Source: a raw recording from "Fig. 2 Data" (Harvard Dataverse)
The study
The authors characterize the maturation time of fluorescent proteins in living cells. In this experiment, bacteria (E. coli, inferred) in linear tracks of an agarose microfluidic chip are imaged in phase contrast and GFP. Three strains share the chip: mut1 and mut2 (inferred GFPmut1 and GFPmut2) and MG (inferred non-fluorescent parent, autofluorescence control).

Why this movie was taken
It is one of 20 tracks cropped by the authors from 5 fields; this is mut1, field 2, track 2. The track is 100 µm long and 1.2 µm deep, with flow gutters at the ends (inferred). M9-based medium, logged 34.5 (°C inferred), 40x; promoter not recorded. Top: phase contrast, cells dark. Bottom: GFP channel, brighter means more signal, including autofluorescence. 125 frames, every 3 min (minutes inferred), 0 to 372 min; 0.099 µm per pixel. No stimulus or medium switch is recorded. Fluorescence is smoothed and background-subtracted, with fixed contrast and no bleaching correction; uneven glow may remain. Loose cells outside the track may be another strain.

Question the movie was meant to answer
How do cells in the track grow, divide and move, and how does GFP-channel signal compare between cells and over time?

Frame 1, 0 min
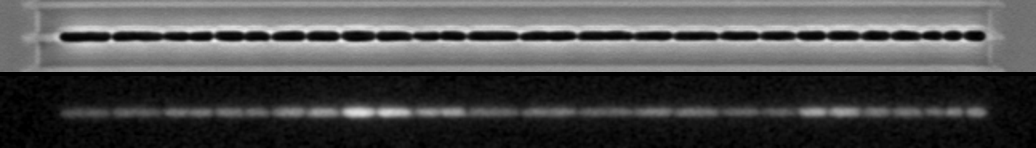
These are E. coli confined single file in an agarose track, probably fed by medium diffusing through the gel. Each rod normally lengthens by inserting new peptidoglycan along its side walls, then an FtsZ-guided septum splits it at mid-cell. Because growth is confined to one line, neighbours tend to be relatives, and elongation should push cells toward the gutters, fastest near the ends. The strain is presumably GFPmut1. Its signal reflects synthesis of the protein and slow oxidation of its chromophore, offset by dilution as cells grow and by any bleaching. With no recorded switch, the movie can follow this balance across lineages, but it cannot isolate maturation.

The track is already nearly full: about two dozen cells form an almost continuous row roughly 90 µm long. Their lengths range from about 2 µm in short, probably newborn cells near one end to over 5 µm, and some rods are pinched at mid-cell, so their division cycles are not synchronized. GFP-channel signal fills each cell body but varies between cells. Two adjacent cells about a third of the way along are brightest, and a weaker bright pair lies nearer the opposite end. Each pair is probably sisters sharing inherited GFP after a burst of expression, though one frame cannot prove kinship. Even the dimmest cells give about three times the signal of the parent strain in a neighbouring track, so every cell here probably carries some GFP above autofluorescence.

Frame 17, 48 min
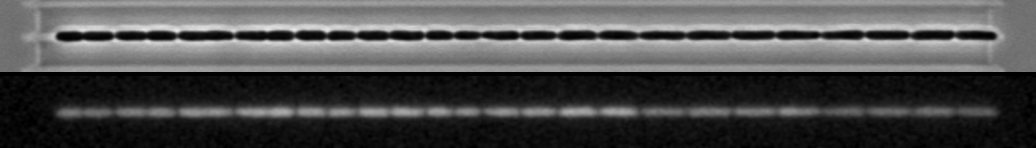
The row is growing exponentially at nearly constant length, because elongation inside the track is matched by cells leaving at both ends. The brightest pair and its two moderately bright neighbours expand from four cells to about a dozen, and their stretch lengthens roughly threefold, suggesting a doubling time just under 30 minutes. New septa appear throughout the row. Cells stay put only at a still point about a third of the way along, inside the bright lineage. Each cell is pushed by all the growth between it and that point, so outer cells move fastest: the weaker bright pair reaches one end by 9 min and is gone by 15 min. Later, end cells project beyond the track, one bent, before disappearing, probably carried off by gutter flow.

The bright lineage fades by about a quarter toward its neighbours' level while most other cells stay similar. This fits an inherited GFP excess being diluted by growth, with ongoing synthesis sustaining the baseline. Uniform bleaching alone would not selectively erase the difference, though it may contribute.

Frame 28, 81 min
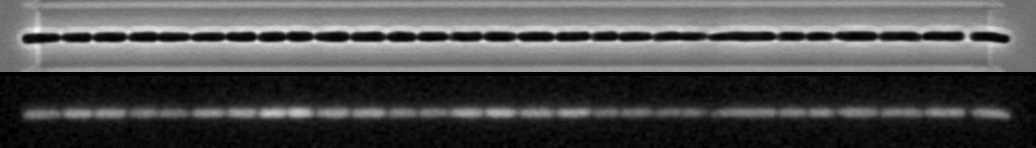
The row still grows exponentially, but more slowly, doubling in about 32 rather than 28 min. A parent-strain track in the same field slows in the same way over its first hour or two, so a shared condition such as temperature or medium is more likely than a burden of GFP. The row now empties mainly through one end. A brighter sister pair travels about 25 µm toward that end between 48 and 75 min, speeding up as more growing cells accumulate behind it. All eight cells ahead of it at 48 min are gone by 81 min, while only about three leave at the opposite end. The still point has therefore shifted to roughly 20–25% along the row. Unequal wall friction or gutter forces could shift it. Exit is stepwise: about two cells vanish between 54 and 60 min, leaving a gap that growth refills.

A cell near that point stands out above its neighbours by 66 min and divides into two similarly bright daughters by 81 min. This supports the idea that bright pairs are sisters sharing inherited GFP. Its gain of about a tenth while elongating suggests that mature GFP is accumulating faster than growth dilutes it, probably after an expression burst.

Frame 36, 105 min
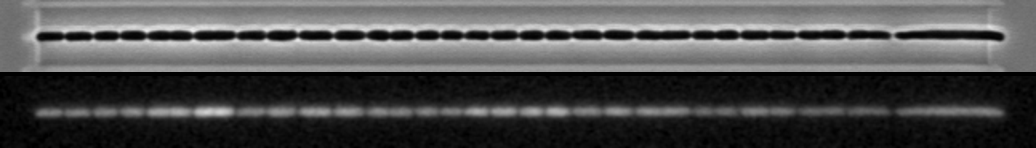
Elongation and division have become uncoupled in one cell. Between 81 and 105 min, this rod in the outer third of the row lengthens from about 7 to 11 µm without visibly splitting, while tracked neighbours divide. Its growth, with a doubling time near 36 min, is close to the row average of about 34 min, so side-wall synthesis continues while septation is delayed. Its GFP signal stays even and close to its neighbours', suggesting that synthesis keeps pace with its growing volume. An SOS block of FtsZ is one possible cause, but these frames cannot identify it.

The filament is pushed about 20 µm to its end as all six cells ahead depart. The bright sisters move the opposite way: five of seven cells ahead leave, and the other two become four. The still point has therefore shifted to roughly 40% along the row, with exit more balanced. The sisters begin to diverge as they elongate: one holds its signal, so synthesis and maturation probably match its dilution, while the one nearer the end fades by more than a tenth.

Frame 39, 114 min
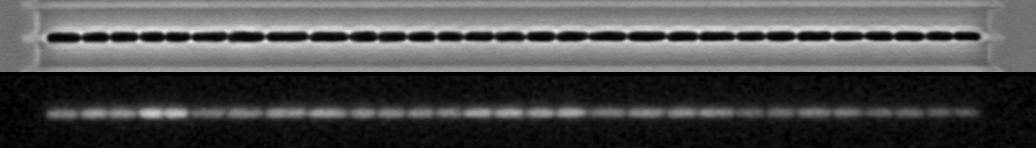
Gutter flow, rather than pushing alone, probably carries the filament away. By 108 min its leading part lies outside the track. Its rear pole then moves about 5 µm in 3 min, twice the advance of the cell behind, opening a roughly 3 µm gap. The exposed part also swings to a new angle, and by 114 min it is gone. No septum is visible beforehand, so whether the filament could still divide remains unknown.

The row behind keeps advancing at nearly 1 µm/min, and its new end cell has divided. The stretch from just behind the brightest cell to this end lengthens about 1.2-fold in 9 min, a doubling time of 33–35 min, so the filament's release did not noticeably change growth. Meanwhile three cells leave the opposite end one by one. The still point is now near 45%, close to balanced exit.

The brightest cell, already pinched at 105 min, resolves into two daughters of similar GFP intensity. Division has partitioned its diffusible GFP about equally without diluting it; only volume growth dilutes it.

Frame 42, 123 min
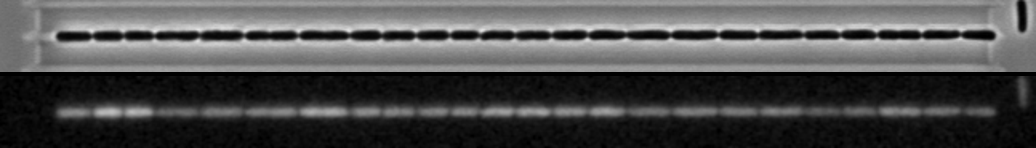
The row is in a phase of elongation with little cell separation. The 24 cells that stay stretch from about 75 to 90 µm in 9 min, still a doubling time near 34 min, yet no new pair clearly separates. As five cells leave, the row keeps its length with 24 longer cells instead of 29, averaging about 3.7 rather than 3.1 µm. Cycles are therefore more aligned than I first suggested, probably after a recent cluster of divisions; a few long rods already look pinched.

Both end cells project out at 117 min. By 120 min one has left the bright sisters' end and two the other, followed by one more from each. The still point shifts back to roughly 30% along the row. A rod then lies crosswise in the far gutter, drifting under 1 µm in 3 min. Its GFP signal is low but nearly three times the parent strain's autofluorescence and close to that of the row's dim far-end cells, so it may well have come from this row; if so, flow does not clear every cell quickly.

The sisters remain brightest while elongating, with one cell left ahead of them.

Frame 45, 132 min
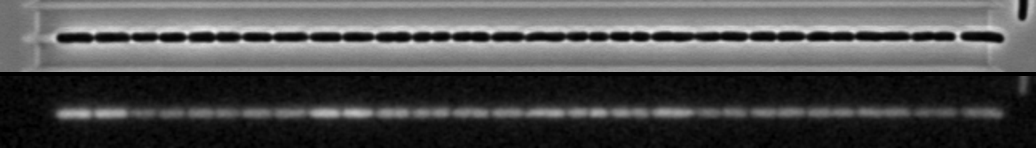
The row now enters a wave of division, as the pinched rods at 123 min suggested. A dim rod behind the bright pair, the longer rod two cells further in and the moderately bright cell beside it each resolve into two by about 129 min. Across the row, the 20 cells that stay become roughly 30, averaging about 3 rather than 3.7 µm. Yet their combined stretch still lengthens about 1.2-fold, from 75 to 90 µm, so septation resets cell length without visibly interrupting side-wall growth. The moderately bright cell's daughters inherit similar GFP signal, as expected for a diffusible protein.

Exit becomes lopsided: three cells leave the far end one by one, but only one leaves ahead of the bright pair. The still point shifts from nearly 30% to about 15% along the row. The far-end cells speed up, while the pair slows to about 0.3 µm/min. Both its cells lengthen without visibly dividing and stay bright. Unequal wall friction or drag on the projecting far-end cell could explain the imbalance.

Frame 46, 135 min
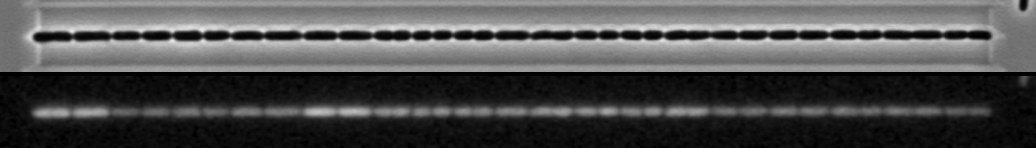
Growth is now expelling the row more evenly in both directions. The bright sister pair, now first at its end, advances about 2 µm in 3 min to the track mouth, more than twice its recent speed. The other bright pair, a third of the way along, barely moves, while cells nearer the far end shift progressively faster, up to about 3 µm. The still point has therefore returned from about 15% to nearly 40% along the row. Stretching between landmarks still implies a doubling time near 34 min, so force balance changed rather than growth.

The projecting far-end cell, already separated by a small gap, is gone. The rebound fits release from gutter drag, but because the gap probably means it was no longer pulling the row, easing wall friction is equally possible.

The division wave is still running in the middle of the row. Several rods that were only pinched at 132 min now resolve into daughters about 2 µm long, among them the short cells just beyond the second bright pair. Both end sisters instead keep lengthening without separating; faint mid-cell dips in their GFP signal may mark early septa.

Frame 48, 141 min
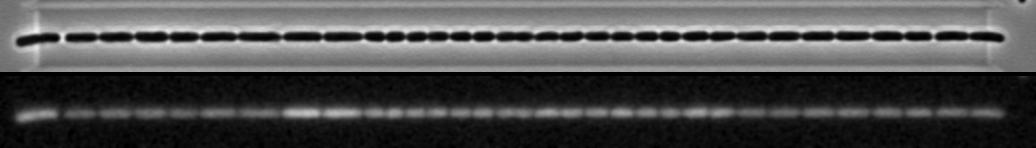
The row is now close to balanced exit: growth pushes both halves outward from a still point nearly halfway along it. Cells there stay in place, while those near either end advance about 2–3 µm every 3 min. The 27 or so cells that stay and remain in the column behind the bright end cell lengthen together about 1.13-fold in 6 min, again a doubling time near 34 min, so growth remains steady while the push-out pattern shifts.

One bright end sister is gone by 138 min, and two far-end cells leave by 141 min. The remaining sister lengthens and slides half out of the mouth, tilting as it loses wall support. A gap of about 0.5 µm opens behind it, probably because gutter flow has begun pulling it. Its faint GFP dip has not become a visible separation, so septation stays unproven.

This lineage is disappearing while still bright: position, rather than dilution, removes its GFP from the track. The inner bright pair also elongates undivided, drifting slowly toward the same end.

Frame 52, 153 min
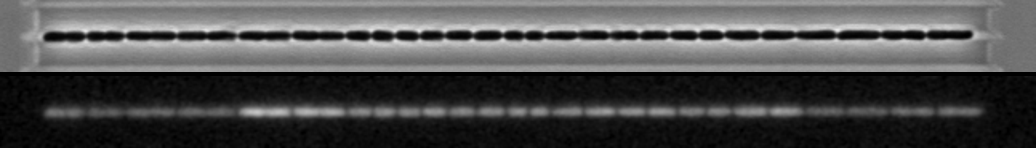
The row is back in an elongation phase that is now ending in a fresh wave of septation. The 26 cells that stay lengthen together about 1.27-fold, a doubling time near 35 min. Few clearly separate until 153 min, when mid-cell constrictions appear in the bright inner pair and in the four cells ahead of it. Weak GFP dips mark some of these sites. Nearby cells are therefore close in cycle stage, probably because they arose from the same earlier division wave.

Elongation is not uniform. The four short cells just beyond the pair lengthen only about 1.15-fold, and a rod a little farther along, itself dividing into two, less than 1.1-fold. The pair lengthens about 1.3-fold, and the far part of the row nearly as much. The cells lying between these two slow stretches grow at close to the usual rate, so slowing is confined to particular cells, perhaps by cycle stage or by an inherited state.

The projecting bright sister is gone by 144 min; two dim cells follow it, while four leave the far end singly. The still point stays near mid-row until 150 min, then shifts to about 30%, nearly halting the pair. The pair remains brightest while elongating, so synthesis and maturation probably still offset much of its dilution.

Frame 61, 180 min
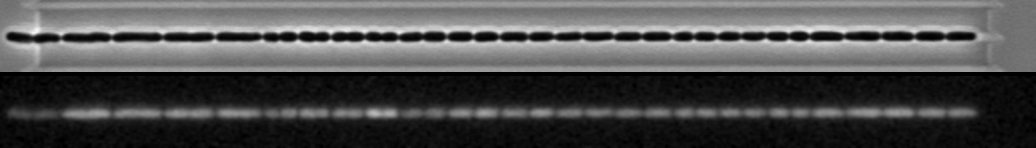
The division wave completes, and the row then elongates at visibly unequal rates. By 156 min the constricted cells resolve: the bright pair becomes four, and the four cells ahead become eight. The quartet then lengthens almost 1.9-fold from 153 to 180 min, a doubling time near 30 min, while the four short cells behind it lengthen only about 1.4-fold and a short pair near mid-row about 1.3-fold, doubling in roughly 60 and 70 min. This lasts most of a cycle, so cell-cycle stage alone explains it poorly. A lineage lying between the two slow groups doubles in about 34 min, so distance from the mouth does not explain it either. Followed back, both slow groups and the normal lineage between them descend from one cell present at 48 min, which makes a state inherited by some descendants but not others the likelier cause. The slow cells bring the row's average doubling time to nearly 40 min.

The quartet fades toward its neighbours, so dilution now probably outpaces synthesis and maturation. The innermost slow cell instead becomes the brightest and shows two GFP lobes by 180 min; slow dilution may help, but its slow neighbours stay dimmer, suggesting extra expression.

Exit is near balanced, with the still point around mid-row, drifting to about 40%. At 171 min the near-end cell, tilted out of the mouth, slips between the two exposures, then vanishes, supporting removal by gutter flow.

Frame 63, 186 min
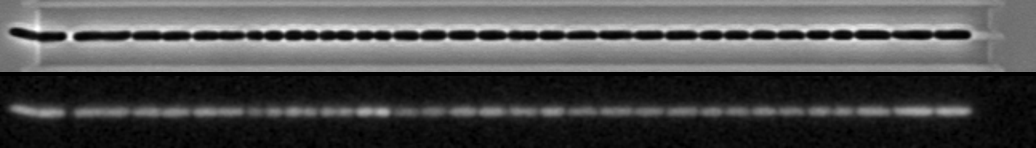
Two sets of cells at different points of their history now reach division together, at very different sizes. In the former bright quartet, born at about 153–156 min, the two inner rods, about 5.5–6 µm long, develop mid-cell constrictions and GFP dips by 186 min. The slower cells behind them resolve into, or nearly complete, daughters of only about 1.5–2 µm. These slow mothers were born about 20 min earlier, in the wave of 132–138 min, at roughly 2 µm, so their cycle lasted nearly 50 min against about 35 min, and they added only about 1.5 µm against nearly 3 µm. A longer cycle ending at a smaller size fits the known tendency of slow-growing *E. coli* to divide smaller. The quartet still lengthens at a doubling time near 30 min, against roughly 50 min for the slow group and 36 min for the row as a whole, so the growth difference persists.

The brightest slow cell's two GFP lobes coincide with its constriction and stay similarly bright, supporting nearly equal partitioning.

Exit is close to balanced, with the still point near 45%. The dim end pair vanishes by 183 min and two far-end cells leave one by one. The quartet's leading rod then projects and bends, and opens a 0.7 µm gap behind it, probably because gutter flow is pulling it.

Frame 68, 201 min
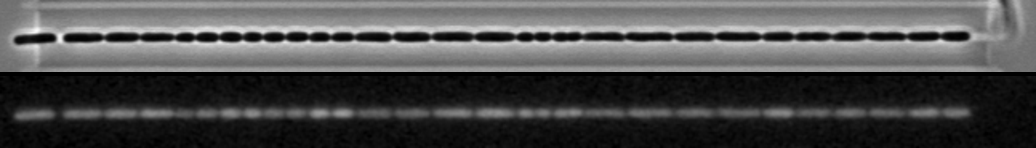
The quartet's division wave finishes and the row returns to elongation. Its leading rod is gone undivided by 189 min, while the other three split by 192 min. No other new pair clearly separates, yet cells keep lengthening. The unequal growth persists into a second cycle: the slow eight still double in about 50 min, against roughly 35 min for the four quartet daughters left and the rest. This favours an inherited or lasting local difference over cycle stage. The bright pair within the slow group stays brightest but fades slightly, so even slow dilution probably now exceeds synthesis and maturation.

Exit is balanced, with three cells lost from each end. The still point swings from about 35% to 60% along the row as the projecting far-end cell appears and departs, then settles near mid-row, consistent with changing end drag.

A rod appears in the far gutter by 192 min with almost no GFP signal, no more than the parent strain's autofluorescence and unlike the brighter cell just lost. It is therefore probably from another strain.

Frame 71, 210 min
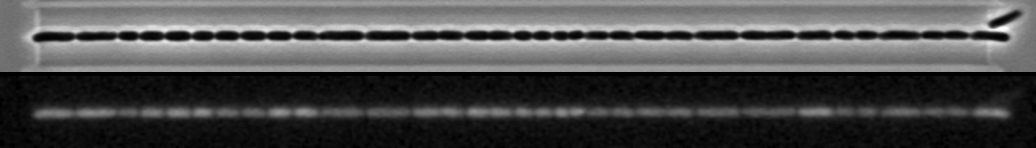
The row begins another division wave while differing growth rates persist. A long rod near the middle, one just beyond the short central cells and two nearer the far end each resolve into two by 210 min, while others are pinched. The slow eight lengthen only about 1.11-fold in 9 min, doubling in nearly 60 min. The short central cells, descended from the slow mid-row pair of 180 min, gain less than 10% while they become four cells of only about 1.6–2 µm, whereas the stretches on either side of them double in about 35 min. They are thus a second slow group that has kept its pace through a division, as the slow eight did. Distance from the mouth alone therefore explains the slow growth poorly.

Two cells leave the near end and one the far end; the still point settles near mid-row. Between 204 and 207 min, a cell almost wholly inside each mouth disappears, faster than row growth could expel it, strengthening the case for gutter flow. Small gaps behind the new end cells close by 210 min, so a gap need not mean imminent loss.

The bright slow pair remains distinct without dividing. A nearly GFP-negative rod at the far mouth is probably another strain.

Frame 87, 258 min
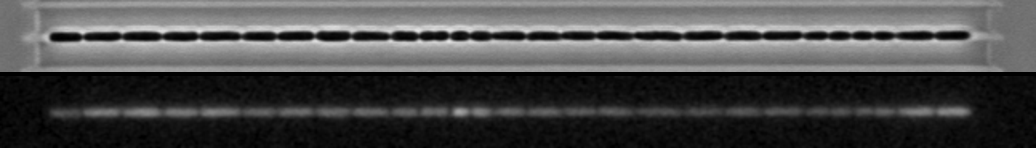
Growth slows most in the short central pair, which becomes prominent as the rest of the row dims. From 210 to 258 min, its cells lengthen only about 1.3- to 1.4-fold without dividing, a doubling time of roughly 90–150 min. The two cells on the near-end side are also slow, doubling in about 85 min, and one is pinching into two very short daughters. Much of the far half still doubles in about 35 min and passes through another division wave around 240–250 min. This extends the slow growth of the second group into a further cycle.

The near-end cell of the pair becomes the brightest in the row. Its signal rises only slightly, its partner's falls a little, and their slow neighbours lose about a quarter, while fast-growing dim lineages near the still point expand and lower the typical signal of the row. Synthesis in the brightest cell therefore probably just outpaces its small dilution; slow growth alone is insufficient, since its slow neighbours fade, so expression probably differs too. Damage or a local restriction could cause the slowing.

The earlier bright slow pair, doubling in nearly 50 min, leaves by 243 min, pinched but not visibly separated. The still point wanders between about 50% and 70% along the row, so the central pair drifts 9–10 µm toward the near mouth.

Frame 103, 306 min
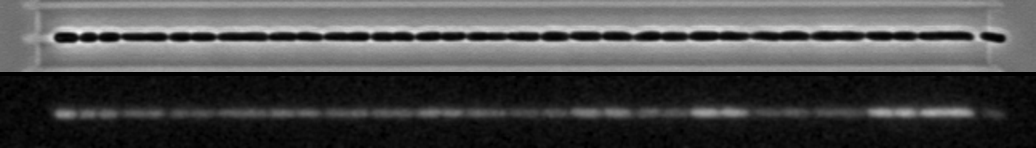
Slow growth travels with the central lineage. The row carries its brighter cell about 38 µm to the near mouth, yet the cell lengthens only about 1.3-fold in 48 min and does not visibly divide. Its partner nearly doubles and splits into daughters of about 2 µm. This argues against the fixed local restriction I suggested and favours an inherited or damaged state. The brighter cell also dims slightly, so synthesis has probably fallen; bleaching may contribute.

Meanwhile, a modest-signal cell in the far half divides by 267 min, and its lineage becomes the brightest by 306 min while lengthening about threefold, a doubling time near 30 min. Two other far-half cells stay bright or brighten, then divide by 306 min. Gain despite rapid dilution points to raised expression, with maturation keeping up.

All 12 cells originally ahead of the central pair leave at the near end, including their descendants. The still point lies about 60–75% along the row. A GFP-positive rod in the near gutter at 267 min probably came from it.

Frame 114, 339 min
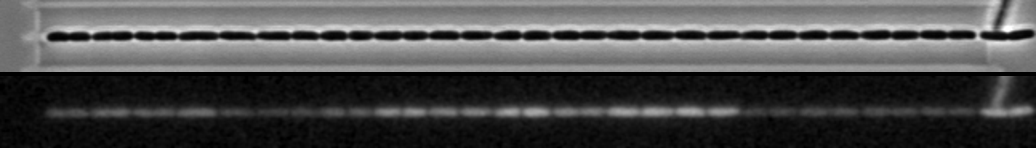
Differences in expression, rather than growth rate, now set most of the GFP pattern. The mid-row bright pair lengthens about 2.2-fold, a doubling time near 30 min, and becomes four still-bright cells. A dimmer cell a few places toward the near end doubles its signal while doubling in length, then divides into two bright daughters. The four dim cells beyond the bright pair double in about 32 min and become eight by 339 min, yet stay dim, though still about two and a half times the parent strain's autofluorescence. Higher synthesis, with maturation keeping up, probably sustains the bright lineages; lasting promoter or inherited differences could underlie it.

The slow lineage leaves at the near end by 312 min, and the stretch still tracked doubles in about 34 min. The still point stays about 65–80% along the row. The bright far-end group exits one or two cells at a time until its last cell divides at the mouth. A GFP-bright rod with the same signal as that group, probably one of them, lies crosswise there at 318–324 min and is gone by 327 min. Another, dimmer GFP-positive rod lodges there from 333 min, suggesting uneven gutter clearance.

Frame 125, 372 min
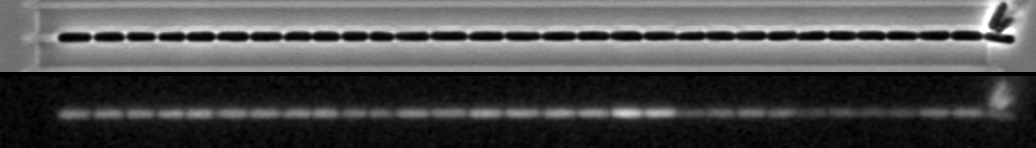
Expression is changing within lineages about as fast as the cells divide. The bright quartet doubles in about 30 min and becomes eight by 366 min, and its branches diverge. The cell next to the dim group brightens by more than a third as it elongates and passes the gain to both daughters, so its synthesis and maturation outpace dilution. The other three cells fade by about a tenth to a quarter, as does the nearer bright pair after becoming four, so dilution probably now exceeds synthesis there. Conversely, three of the six dim cells brighten by well over half, one of them dividing by about 360–366 min near the far end, while the other three stay dim. These shifts favour transient expression fluctuations over the lasting differences I suggested at 339 min.

Division is closely aligned in the dim group: six cells become twelve by 366 min, most after 360 min. The tracked stretch doubles in about 31–32 min, slightly faster than before, perhaps because the slow lineages have left.

The still point remains near 75–80% along the row, so most cells exit at the near end. GFP-positive rods crowd the far gutter by 366–372 min, though their origin is unclear, again suggesting incomplete clearance.

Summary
Confined *E. coli* grow along one line, so elongation pushes cells outward from a shifting still point, and the row stays nearly full while cells leave at both ends. Average doubling slows from about 28 min in the first 48 min to 33–34 min by about 100 min and nearly 40 min at 155–205 min, then recovers to about 32 min by the end. The early slowing also occurs in a parent-strain track of the same field and another GFPmut1 track, so its cause is shared, perhaps temperature or medium; the later dip owes much to slow lineages. Division alternates with elongation in loosely aligned waves, for example around 126–138, 153–156 and 186–192 min, without visibly interrupting growth. One rod reached about 11 µm undivided by 105 min, then was lost, probably to gutter flow. Two slow groups, distinct by 153 min, trace back to one cell present at 48 min; the second left by 312 min. The still point ranged from about 15% to 80% along the row, making exit at the near end dominant late.

GFP signal reflects synthesis and maturation against dilution and possible bleaching. The initial bright lineage faded by 48 min. Typical signal fell by about a third between 190 and 230 min as dim lineages near the still point expanded, then partly recovered by 372 min. A mid-row group that brightened by 306 min split by 372 min into fading branches and one that brightened further.

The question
The movie answers growth, division and movement clearly. Cells double in about 28–40 min on average, split near mid-cell and move faster the farther they lie from the still point (48, 114, 132, 153 and 372 min). It answers the GFP comparison partly. Relative differences are clear: sisters usually start alike but can diverge, bright lineages fade within one or a few generations, and others brighten (0, 48, 105, 153, 258, 306 and 372 min). The parent-strain track of the same field is several times dimmer, and even the dimmest cells here stay about twice as bright as it, so the differences are mostly GFP and not autofluorescence. The movie cannot separate synthesis, maturation, dilution and bleaching, because synthesis never stops by design. Maturation time is therefore not measurable here. Where gutter cells came from is also often uncertain.

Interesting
1. Slow growth runs in a family. The slow eight stayed slow across a division (153–210 min), and the central cells stayed slow for more than two hours, one while carried about 38 µm (258–306 min). Both groups share an ancestor at 48 min, yet a sister lineage lying between them grew normally, which argues against local starvation and for an unequally inherited state. In other work, old-pole daughters elongate more slowly and carry more damaged-protein aggregates [PMC11578582]. Row order here gives the older pole to the slow sister of one pair but not to the slowest cell after 210 min, so pole age alone is not enough. Persistence and kinship are fairly sure; cause is not. Test: track pole age in many tracks, with stress or aggregate reporters.

2. Slow cells take longer to divide and still divide smaller. Slow cells born at about 2 µm at 132–138 min divided nearly 50 min later at about 3.5 µm, while fast relatives of the row born at 153–156 min constricted about 35 min later at 5.5–6 µm (186 min). Added length may scale with growth rate within one clone. Moderately sure, from few cells. Test: measure added length per cycle, with FtsZ and replication markers.

3. Position selects lineages: cells near the still point are retained, and even bright or slow cells are lost once pushed outward. Wandering of that point may be driven by end drag or wall friction. Retention is sure; the driver is a guess. Test: vary gutter flow and track surface, and trace ancestry.

